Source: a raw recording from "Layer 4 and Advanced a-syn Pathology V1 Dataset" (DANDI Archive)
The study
Alpha-synuclein preformed fibrils, which seed Lewy-like aggregates, were injected into mouse primary visual cortex (V1). Neuronal calcium was then imaged in vivo, in layer 4 at 3-6 months and in other mice at an advanced stage of pathology.

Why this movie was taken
It is a visual stimulation run (labelled DG, read as drifting gratings) in live Scnn1a-Cre:GCaMP8s mouse 1087, 4 months after injection. The file does not say whether this mouse got fibrils or was a control, and stimulus times are not stored. Two-photon imaging; GCaMP8s, targeted mainly to layer 4 excitatory neurons, brightens when they fire and does not label aggregates. Left: fluorescence, fixed contrast. Right: same field, rise above each pixel's 30th percentile in this clip, 0% (black) to +52% (white); decreases are not shown, fine speckle is noise and embossed edges are tissue motion. The clip is an excerpt, 0 to 59.6 s, 150 frames about 0.4 s apart, each averaging 4 raw frames (10 Hz). Frames were rigidly aligned and smoothed; bleaching was not corrected. Scale not recorded; the view may be rotated or mirrored.

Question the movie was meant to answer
Which cells or regions, if any, change in fluorescence during the run, when, and are changes shared or individual?

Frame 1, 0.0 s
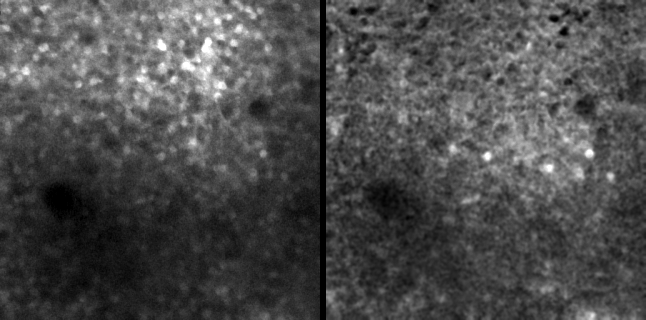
Layer 4 excitatory neurons of V1 fill this field as small, densely packed cell bodies. In V1 generally, they receive visual thalamic input and recurrent cortical input, and pass activity on, largely to layer 2/3. Spikes open voltage-gated calcium channels, and GCaMP8s brightens within tens to hundreds of milliseconds and fades more slowly, so at 0.4 s per frame a burst of spikes appears as one lit soma. Drifting gratings should recruit different neurons according to their preferred orientation, and the run tests whether such responses occur here; in fibril-injected mice, aggregates might alter them, but this animal's treatment is unknown.

At the start the network is already partly active. About half a dozen scattered somata stand well above their own low-activity level, while many neighbours, including most of the brightest cells in the raw image, do not; resting brightness probably reflects expression, depth and optical access as much as firing. A fainter, diffuse rise surrounds the active cells, consistent with calcium in dendrites and axons of the neuropil, though out-of-focus cells or fluorescence not yet bleached could contribute. The two dark, rounded gaps are probably blood vessels, which lack the indicator. Without stimulus times, this activity could be visually evoked or spontaneous.

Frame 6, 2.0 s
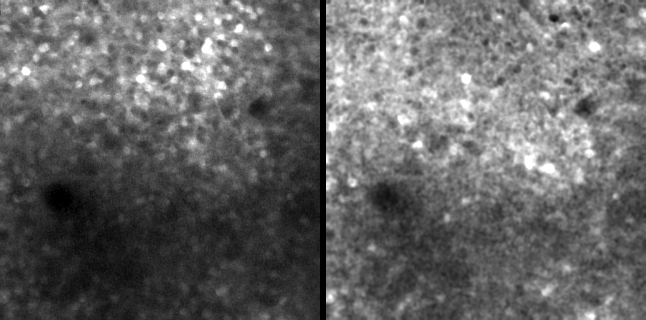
The layer 4 network goes from sparse, individual firing to a shared burst of activity. Over the first second the diffuse signal sinks while a few somata fire on their own schedules: one peaks at 0.4 s and fades by 1.2 s, while a neuron farther toward the smaller vessel gap stays lit longer. The surrounding tissue begins to recover at 1.6 s. By 2.0 s it has brightened across much of the field, with many somata standing out, some newly active and others active again after the lull.

Neurons sharing excitatory drive would produce this, with neuropil summing calcium from many dendrites and axons while only the more strongly driven somata stand out. A grating onset, an arousal or movement change, or a spontaneous synchronous event could each be the trigger. A focus shift may add to the diffuse rise, but explains the selective, bright somata poorly. Because the diffuse signal fell and then returned, bleaching is an unlikely main explanation for its initial level.

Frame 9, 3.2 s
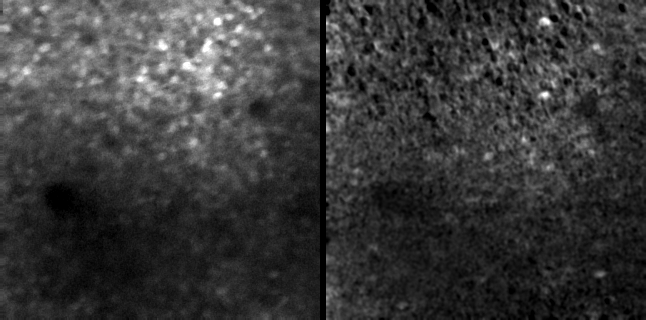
The shared burst ends within about a second, and layer 4 returns to sparse, individual firing. Diffuse neuropil signal has already fallen at 2.4 s, holds or partly recovers at 2.8 s, and is low almost everywhere by 3.2 s, as expected if common drive stops and calcium is cleared. Somata follow different courses: a strongly active neuron left of the field's centre stays lit through 2.8 s, then drops out, while the pair below the smaller vessel gap dims unevenly. Meanwhile a neuron just left of that gap lights up at 2.8 s and remains bright, as does an isolated cell in the dim tissue far from both gaps. Such late activity could reflect different stimulus preferences or spontaneous firing.

At 3.2 s somata are smeared and their edges embossed, so the brain probably moved, perhaps as the mouse did. A focus shift may therefore exaggerate the final drop, and dark somata there should not be read as suppressed neurons.

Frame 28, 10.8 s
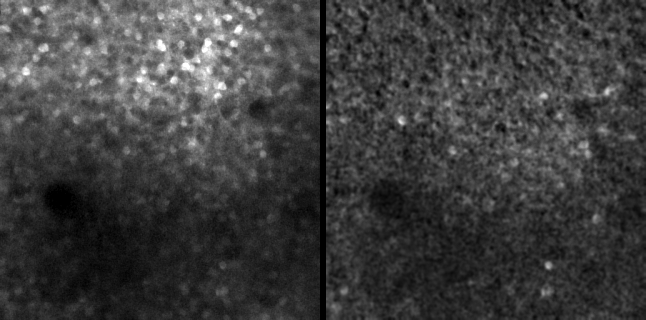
Layer 4 now runs mostly on individual firing, with broad rises that are smaller than the earlier burst but recur. After the burst the diffuse signal reaches its trough at 4.0 s and is still low at 4.4 s, with somata sharp, so the burst's end was not just the motion at 3.2 s. It then rises at 4.8 s, again at 6.0–6.4 s and, after a low at 8.8 s, at 9.6 s. The 4.8 s rise reaches the whole field and is proportionally largest below and left of the smaller vessel gap and in the dim tissue. Shared neuropil input probably contributes, but tissue shifts at 4.8 and 9.6 s mean motion may add.

Several neurons fire repeatedly, on different schedules. One above the smaller gap is bright at 5.6 and 8.4 s but not at 7.2 s, and the neuron left of that gap is lit again at 8.4 s, while neuropil is fairly quiet. Below the gap, one neuron is active at 5.6 and 7.2 s and from 8.8 s, and a lower-left neighbour joins it only at 9.6 s, when neuropil also rises. Local shared input probably adds to cell-specific drive. By 10.8 s those two have dimmed and other scattered cells are lit. Grating tuning could explain this turnover, but so could spontaneous firing.

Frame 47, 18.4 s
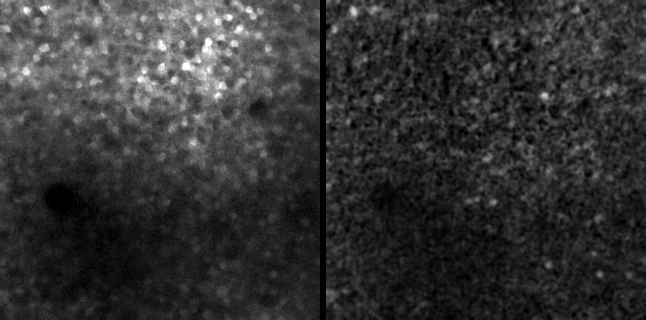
Layer 4 stays in sparse, individual firing, with no return of the field-wide burst; diffuse signal stays nearly level to 17.2 s, dips at 18.0 s and is back close to that level at 18.4 s, as expected if shared drive is weak. Two neurons near the smaller vessel gap show different time courses. The one above the gap is very bright at 12.0 s, fades through 14.4 s, is weak at 15.6–16.0 s and returns at 16.4–17.2 s, to roughly two-thirds of its earlier peak. The one left of the gap is modestly lit at 10.8 and 12.0 s, bright from 12.4 to 18.0 s, then fading at 18.4 s. GCaMP8s decays too fast for one brief burst to explain that plateau, so sustained or repeated firing is likely. Embossed tissue and a dark edge beside this neuron show a focus shift from about 12.4 to 17.2 s, which may exaggerate its signal and rules out reading dark somata as suppressed. The neuron is still bright at 17.6–18.0 s, when the tissue is sharp again, so the shift alone does not explain its activity.

In the dim tissue far from both gaps, two neighbouring neurons remain moderately active, one more evident from 13.2 s. Preferred gratings or spontaneous firing could drive any of these cells.

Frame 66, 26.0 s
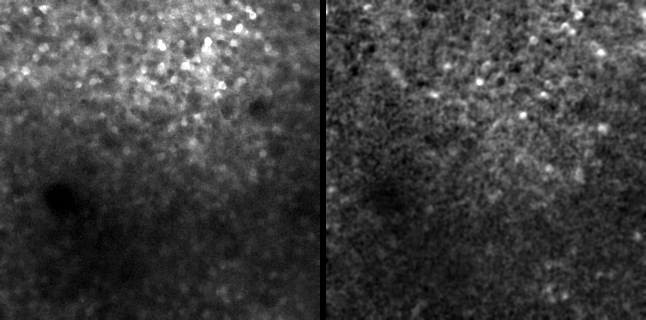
Layer 4 passes through a lull and then enters another broad rise. Before the lull, the neuron left of the smaller vessel gap fires strongly again at 20.8 s, as do a neuron at that gap's lower edge, closer to it than the one active at 9.6 s, and one of the pair in the dim tissue. The first two are near baseline by 22.4 s, while the dim-tissue neuron fades more slowly and brightens again around 23 s. Strong motion at 19.2–19.6 s and milder embossing at 22.4 s make those moments unreliable for individual cells.

At 22.0, 23.6 and 24.4 s somata are sharp, yet the broad signal is low, so smearing does not explain the lull. It lifts briefly at 24.8 s, falls back at 25.2 s, then rises in one 0.4 s step and stays up to 26.0 s, about 25% above the 24.4 s trough and nearly equally in dense and dim tissue. The neuron at the gap's lower edge is lit from 25.2 s, a soma at the edge of the dim tissue from 24.8 s, and scattered others join by 26.0 s. Shared drive, from a grating, arousal or spontaneous synchrony, probably recruits neurons unequally, but embossing at 25.6–26.0 s and the even rise leave room for motion or a brightness change. The recovery argues against bleaching as the lull's cause.

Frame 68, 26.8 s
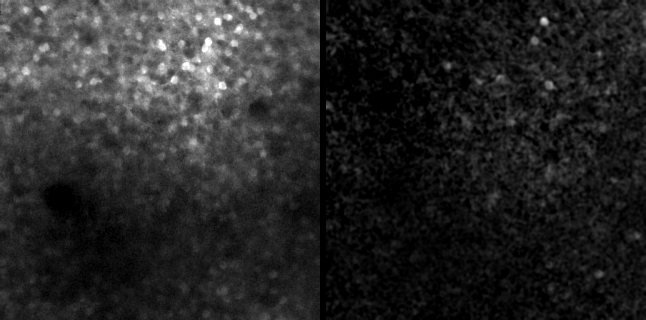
Layer 4's broad rise collapses within 0.8 s, faster than the early burst ended, leaving a few individually active neurons. Diffuse neuropil signal falls at 26.4 s and is low nearly everywhere by 26.8 s, lingering faintly below and left of the smaller vessel gap, the same patch that tended to stay active before. The neuron at that gap's lower edge and several bright somata nearer the field's centre fade with it, as expected if common drive stops and calcium is cleared. Embossing at 26.4 s shows tissue motion; at 26.8 s somata are sharp, but a focus or brightness change may still deepen the uniform drop.

Other neurons do not follow the group. Two in the densely labelled region well above the gap, and one closer to its upper left, stand out at 26.4 s and stay lit, though dimmer, at 26.8 s. In the dim tissue, a soma near the field's edge that was lit during the rise fades to about half but remains visible, and one of the earlier pair stays weakly lit. Later or longer cell-specific firing, from tuning or spontaneous activity, probably outlasts the shared drive.

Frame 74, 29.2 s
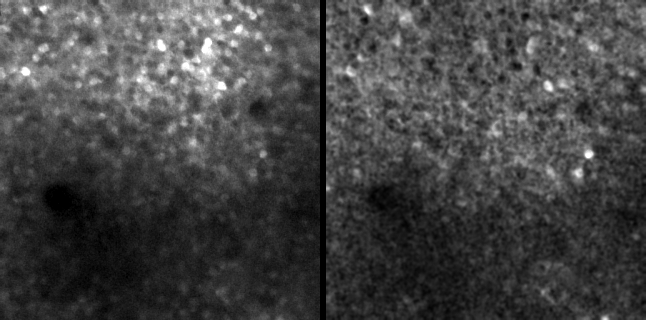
Layer 4 falls into a deeper lull, then enters another broad rise. A weak central neuropil rise at 27.6 s vanishes by 28.0 s, when nearly the whole field, dim tissue included, sits at or below its low-activity level. Somata remain sharp during so uniform a dip, so a brief brightness or small focus change probably contributes, and it should not be read as active silencing.

A few neurons lead the recovery. The one below the smaller vessel gap that was active at 9.6 s, and another above and left of the gap, are lit by 28.4 s, while neuropil is still quiet, and strengthen by 28.8 s. The diffuse signal then climbs further by 29.2 s, to 18–35% above the 28.0 s trough in every part of the field, dim tissue included, and the first neuron's lower-left neighbour becomes bright, as it did with that neuron at 9.6 s. Many somata do not stand out from this rise. Shared input probably builds on cell-specific drive, with the most responsive cells crossing threshold first; a grating, arousal or spontaneous synchrony could supply it. Slight embossing at 29.2 s and the evenness of the rise leave some contribution from motion or brightness possible.

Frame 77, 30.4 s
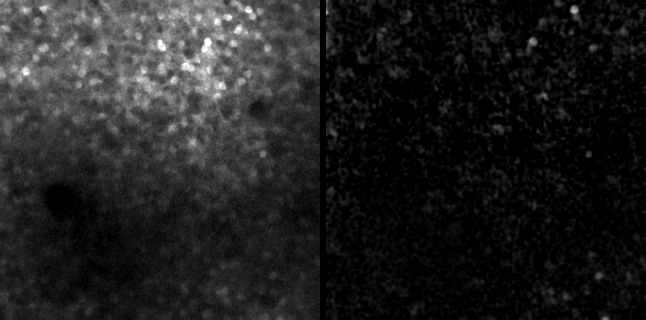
The broad rise in layer 4 winds down unevenly over about a second, then drops to another field-wide lull. Diffuse neuropil signal falls by 29.6 s, persists at a lower, patchy level at 30.0 s, and is almost gone by 30.4 s, consistent with waning shared drive. The last drop reaches the dim tissue too while somata stay sharp, so, as at 28.0 s, a brief focus or brightness change probably deepens it.

The neuron below the smaller vessel gap fades step by step to a faint remnant, as expected if firing stops and calcium is cleared; its lower-left neighbour has faded too. Above and left of the gap, the early-leading neuron dims at 29.6 s just as a soma touching it lights up, stays bright at 30.0 s and is faint by 30.4 s. That second cell is the neuron left of the gap that held its long plateau until 18.0 s and fired at 20.8 s. Adjacent cells thus appear to fire in sequence, perhaps through different tuning, though embossing at 30.0 s means motion may alter their brightness. At 30.4 s, two neurons well above the gap and one in the dim tissue still stand out, so some cell-specific activity outlasts the shared rise.

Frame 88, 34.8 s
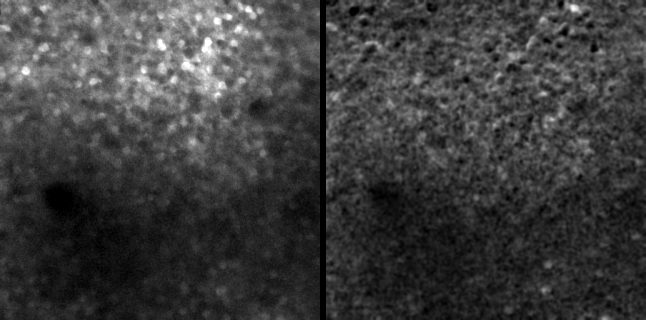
Layer 4 shows strong cell-specific firing while any new shared activity is hard to separate from motion. A neuron at the far edge of the densely labelled tissue, already lit at 30.4 s, is brightest from 31.6 to 32.8 s, when nearly all other cells and the neuropil are quiet. It falls to about half by 33.2 s and dims further by 34.0 s. That course suggests repeated or sustained firing independent of common drive, whether grating-tuned or spontaneous.

Neuropil rises modestly in the dense tissue at 32.8 s with somata sharp, so weak shared input is plausible there. A small group of neurons above the larger vessel gap joins in and remains faintly lit at 34.0 s, as does a neuron in the dim tissue, after the diffuse signal has vanished.

The broad rises at 33.2 and 34.8 s come with embossing, and at 34.8 s many somata look darker than their surroundings, as defocus would produce. The 34.8 s rise is therefore weak evidence for a burst.

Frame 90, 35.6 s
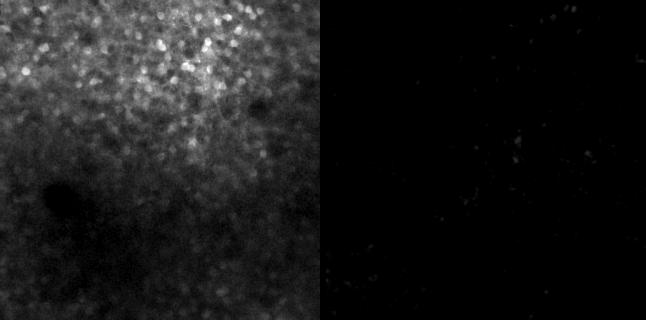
Layer 4 shows a few individually active neurons as the broad signal fades, then a drop too uniform to be read as neural activity alone. By 35.2 s the diffuse rise has roughly halved and embossing has eased, which fits tissue settling after movement and further weakens the case for a burst at 34.8 s, though clearance of some neuropil calcium could contribute.

Several somata now stand out, including two or three well above the smaller vessel gap, one at the far edge of the dense tissue, and a faint pair in the dim tissue. One is ring-shaped, as expected for cytosolic GCaMP largely excluded from the nucleus, so cell-specific firing is plausible here.

By 35.6 s almost all of this is gone within 0.4 s, even in the dim tissue. Somata look crisp while the haze between them darkens, so a focus or brightness change probably adds to any fading activity. Faint remnants, including one near the neuron below the smaller gap, are too weak to call firing.

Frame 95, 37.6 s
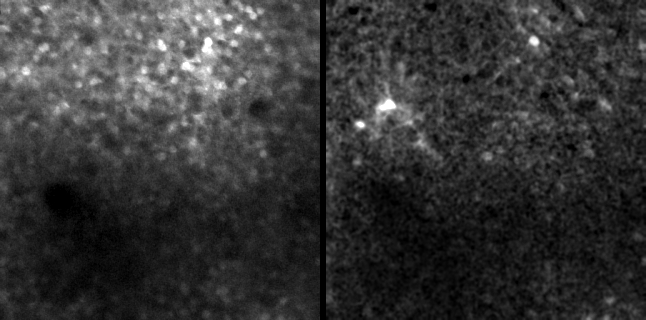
A few layer 4 neurons fire strongly out of the lull, led by one above the larger vessel gap. Activity stays minimal through 36.4 s, apart from faint somata in the dense tissue. This neuron then appears at 36.8 s, brightens sharply by 37.2 s and is brighter still at 37.6 s, which suggests repeated spiking rather than one brief event. Fine processes radiate from the soma as it brightens, probably dendrites that calcium enters as spikes spread back into them or synaptic input arrives, though neighbours' neurites could contribute. A cell beside it follows, as does one well above the smaller gap, so the firing is partly shared, whether grating-driven or spontaneous.

The fainter rise across nearly the whole field at 37.6 s is less certain. Slight softening and dark spots at some somata suggest tissue motion or a focus change, perhaps on top of real neuropil activity. Because the lead neuron lit up before that rise, motion alone explains it poorly.

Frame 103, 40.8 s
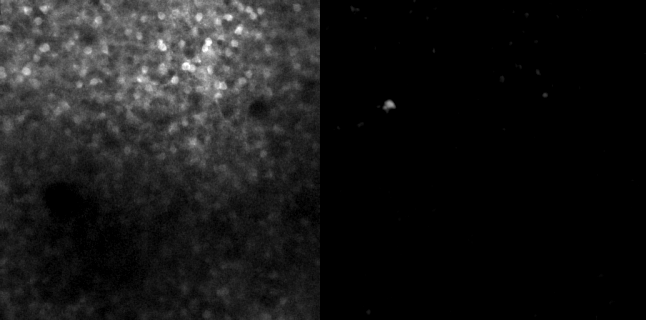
The neuron above the larger vessel gap keeps firing after the activity around it fades, so an event that began partly shared becomes cell-specific. By 38.0 s its soma is still very bright, but most of the radiating processes have gone along with the diffuse signal. Thin dendrites generally clear calcium faster than somata because of their high surface-to-volume ratio, though a small focus change could also hide them. The nearby cell and the one well above the smaller gap dim over the next second, as expected if their firing stops.

The lead neuron itself fades through 38.8 and 39.2 s, then brightens again by 40.4 s while neuropil is nearly silent. Renewed spiking is likely, from its own tuning or spontaneously, but embossing at 39.6 s and more weakly at 40.4 s means motion may add to the rebound. At 40.8 s it remains lit, though dimmer, as the whole field darkens with crisp somata, again suggesting a focus or brightness change rather than silencing.

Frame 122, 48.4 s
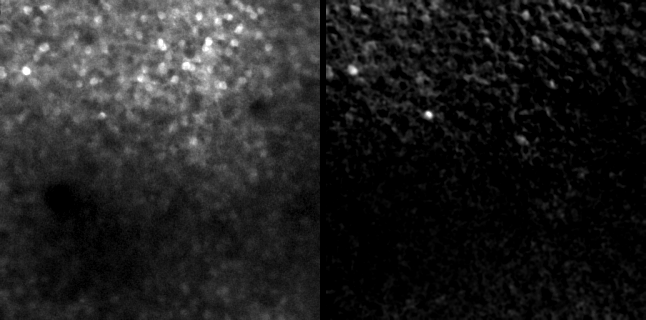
Firing in layer 4 passes from the lead neuron above the larger vessel gap to a new set of cells, most of which switch on almost together. The lead neuron fades from 41.2 s to near baseline by 43.2 s. Meanwhile the whole field brightens by about a fifth, and the dim tissue by a third, within 0.4 s at 41.6 s, then falls back over the next two frames. Tissue is embossed and few somata switch on with it, so it is weak evidence of a burst.

A neuron toward the field's edge brightens from 43.2 s, and about nine more join at 44.0–44.4 s, mostly on the larger gap's side of the field but including one below the smaller gap. Motion is present at 44.0 s, yet many stay lit through 44.8 s, when tissue is sharper and neuropil quiet, so real co-activation is likely. Shared tuning or common input could recruit such a set, and so could spontaneous firing.

Diffuse signal rises at 45.6–46.0 s and drops by 46.4 s, while several of these cells stay lit until about 47 s. The edge neuron holds a steady level through 48.4 s, suggesting sustained firing. Another cluster cell dims twice and brightens strongly at 48.4 s, probably from renewed spiking, but strong embossing makes the size of that rebound unreliable.

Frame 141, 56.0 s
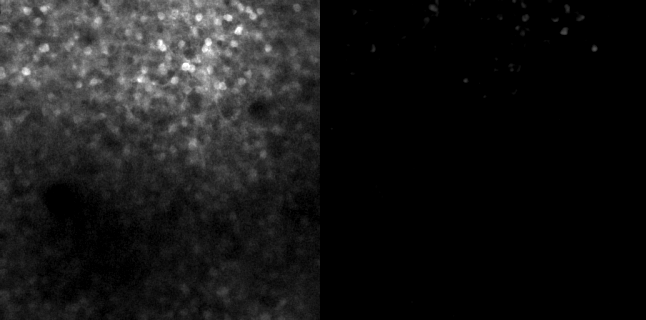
Layer 4 moves from the pair of cluster neurons to a small scattered set, then falls nearly silent before a few of the same cells fire again. One of the pair stays strong through 49.2 s, when tissue is sharper, and halves by 49.6 s, so real activity underlay its brightness at 48.4 s even if motion exaggerated it. The edge neuron fades more gradually after 49.6 s. A neuron at the field's far edge near them, one between the two vessel gaps and one directly above the smaller gap are then lit. The first two are still bright at 50.8 s, which suggests repeated spiking, and all fade by 52.0 s.

At 53.6 s almost nothing rises above its low-activity level, in dim tissue too. The whole field then brightens by nearly a quarter at 54.0 s, the largest single step of the run so far, and loses most of it by 54.4 s; a smaller jump follows at 55.6 s. Few somata light up with these flashes, so motion or a brightness change probably contributes heavily. A neuron well above and left of the smaller gap, lit earlier, returns at 54.8–55.2 s while the broad signal is low and has largely faded by 56.0 s, when the one directly above the gap is modestly lit. Such staggered reactivation favours cell-specific firing, grating-tuned or spontaneous.

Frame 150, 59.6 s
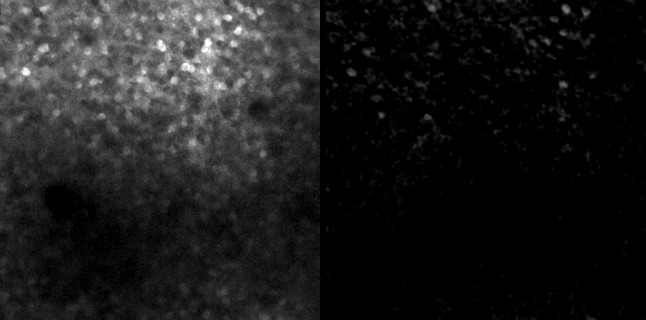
Layer 4 ends the clip with a few neurons firing strongly on their own schedules, while the broad signal flickers in a way that is hard to attribute to shared drive. A neuron below the smaller vessel gap, the repeat responder from 9.6 and 28.8 s, is lit from 56.4 to 57.6 s and gone by 58.4 s. Its lower-left neighbour appears only at 57.6 s and is still lit at 58.4 s. A neuron above and left of that gap switches on at 57.6 s, is very bright at 58.0–58.4 s, then fades, and several somata farther above it light up at 57.6 s too. Staggered timing in the first pair favours cell-specific firing; the joint onset above the gap could reflect common input, grating-tuned or spontaneous.

The diffuse signal rises for one frame at 56.8 s, drops at 57.2 s and stays raised from 57.6 to 58.4 s. From 58.0 s the tissue pattern is distorted and many somata are dark, so motion or defocus probably contributes heavily, including to some of those bright cells. Almost everything vanishes by 59.2 s, and the weak, embossed return at 59.6 s is poor evidence of firing. Across the run, individual responses are better supported than shared ones.

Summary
In V1 generally, layer 4 excitatory neurons combine visual thalamic input with local recurrent input; spikes admit calcium, which GCaMP8s reports in somata and, as a blurred sum, in neuropil. Here, sparse somatic activity at 0.0 s grew into the largest broad rise of the clip at 2.0 s, back to its earlier level by 3.2 s. From 4.4 to 20.8 s individual neurons fired repeatedly on separate schedules; the one left of the smaller vessel gap stayed bright from 12.4 to 18.0 s, partly during a focus shift that it outlasted. From 36.8 s a neuron above the larger gap fired strongly, with process-like signal around it. At 44.0–44.4 s about nine other neurons switched on almost together, mostly on that side of the field. Scattered neurons fired in turn until 58.4 s.

The broad signal rose and fell throughout, usually for one or two frames: at 4.8, 6.0–6.4, 25.6–26.0, 29.2, 34.8, 41.6, 54.0 and 57.6–58.4 s among others. Most of these changes were nearly as large in dim as in dense tissue. It also declined by about 15% over the clip in dense tissue, which could reflect bleaching, focus drift or weaker drive.

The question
The movie answers this partly. Individual neurons clearly change: cells near the smaller gap at 12.0–18.0 s, one at the dense tissue's far edge at 31.6–32.8 s, one above the larger gap at 36.8–40.8 s, and a set of cells at 44.0–47 s. They peak at different times, often while neuropil is quiet. Shared change is real as brightness but uncertain as activity. In layer 2/3 of V1, neuropil fluctuations are coherent over at least 200 µm (PMC5519560), and here somewhat more somata were active when the broad signal was high, even after overall brightness was divided out (correlation about 0.35, against 0.15 for time-shifted traces), so part is probably neural. The evenness of the changes, and embossing at many peaks, mean brightness, focus or motion probably contribute. The 2.0 s rise is the strongest case; the one at 26.0 s is no better supported than that at 29.2 s. Without stimulus times, no change can be tied to gratings, and without treatment or aggregate labelling, none can be tied to pathology. Dark somata cannot be read as suppressed.

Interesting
1. Process-like signal spread from the neuron above the larger gap at 37.2–37.6 s and largely vanished by 38.0 s, while the soma stayed bright. Calcium transients are especially rapid in dendrites and axons (PMC10060165). I am moderately confident the processes are real but less sure they belong to this cell, because focus changes could hide them. Sparse labelling with faster, volumetric imaging would test this.

2. The neuron below the smaller gap fired repeatedly, and its lower-left neighbour lit up at 9.6, 29.2 and 57.6 s, each time about a second after the first had begun to brighten. This could mean similar tuning or graded coupling to shared drive. Confidence is low to moderate: there are three events, and each fell on a broad rise. A different neuron, at the gap's lower edge, was active at 26.0 s. Longer recordings with motion, running and pupil data could test it.

3. About nine neurons switched on within two frames at 44.0–44.4 s, and touching neighbours fired in sequence at 29.2–30.0 s, perhaps through shared input or differing tuning. Many of the first group outlasted the motion at 44.0 s, so confidence in that co-activation is moderate; for the sequence it is low. Repeated gratings with known times, neuropil correction and distance-shuffled correlations would test it.

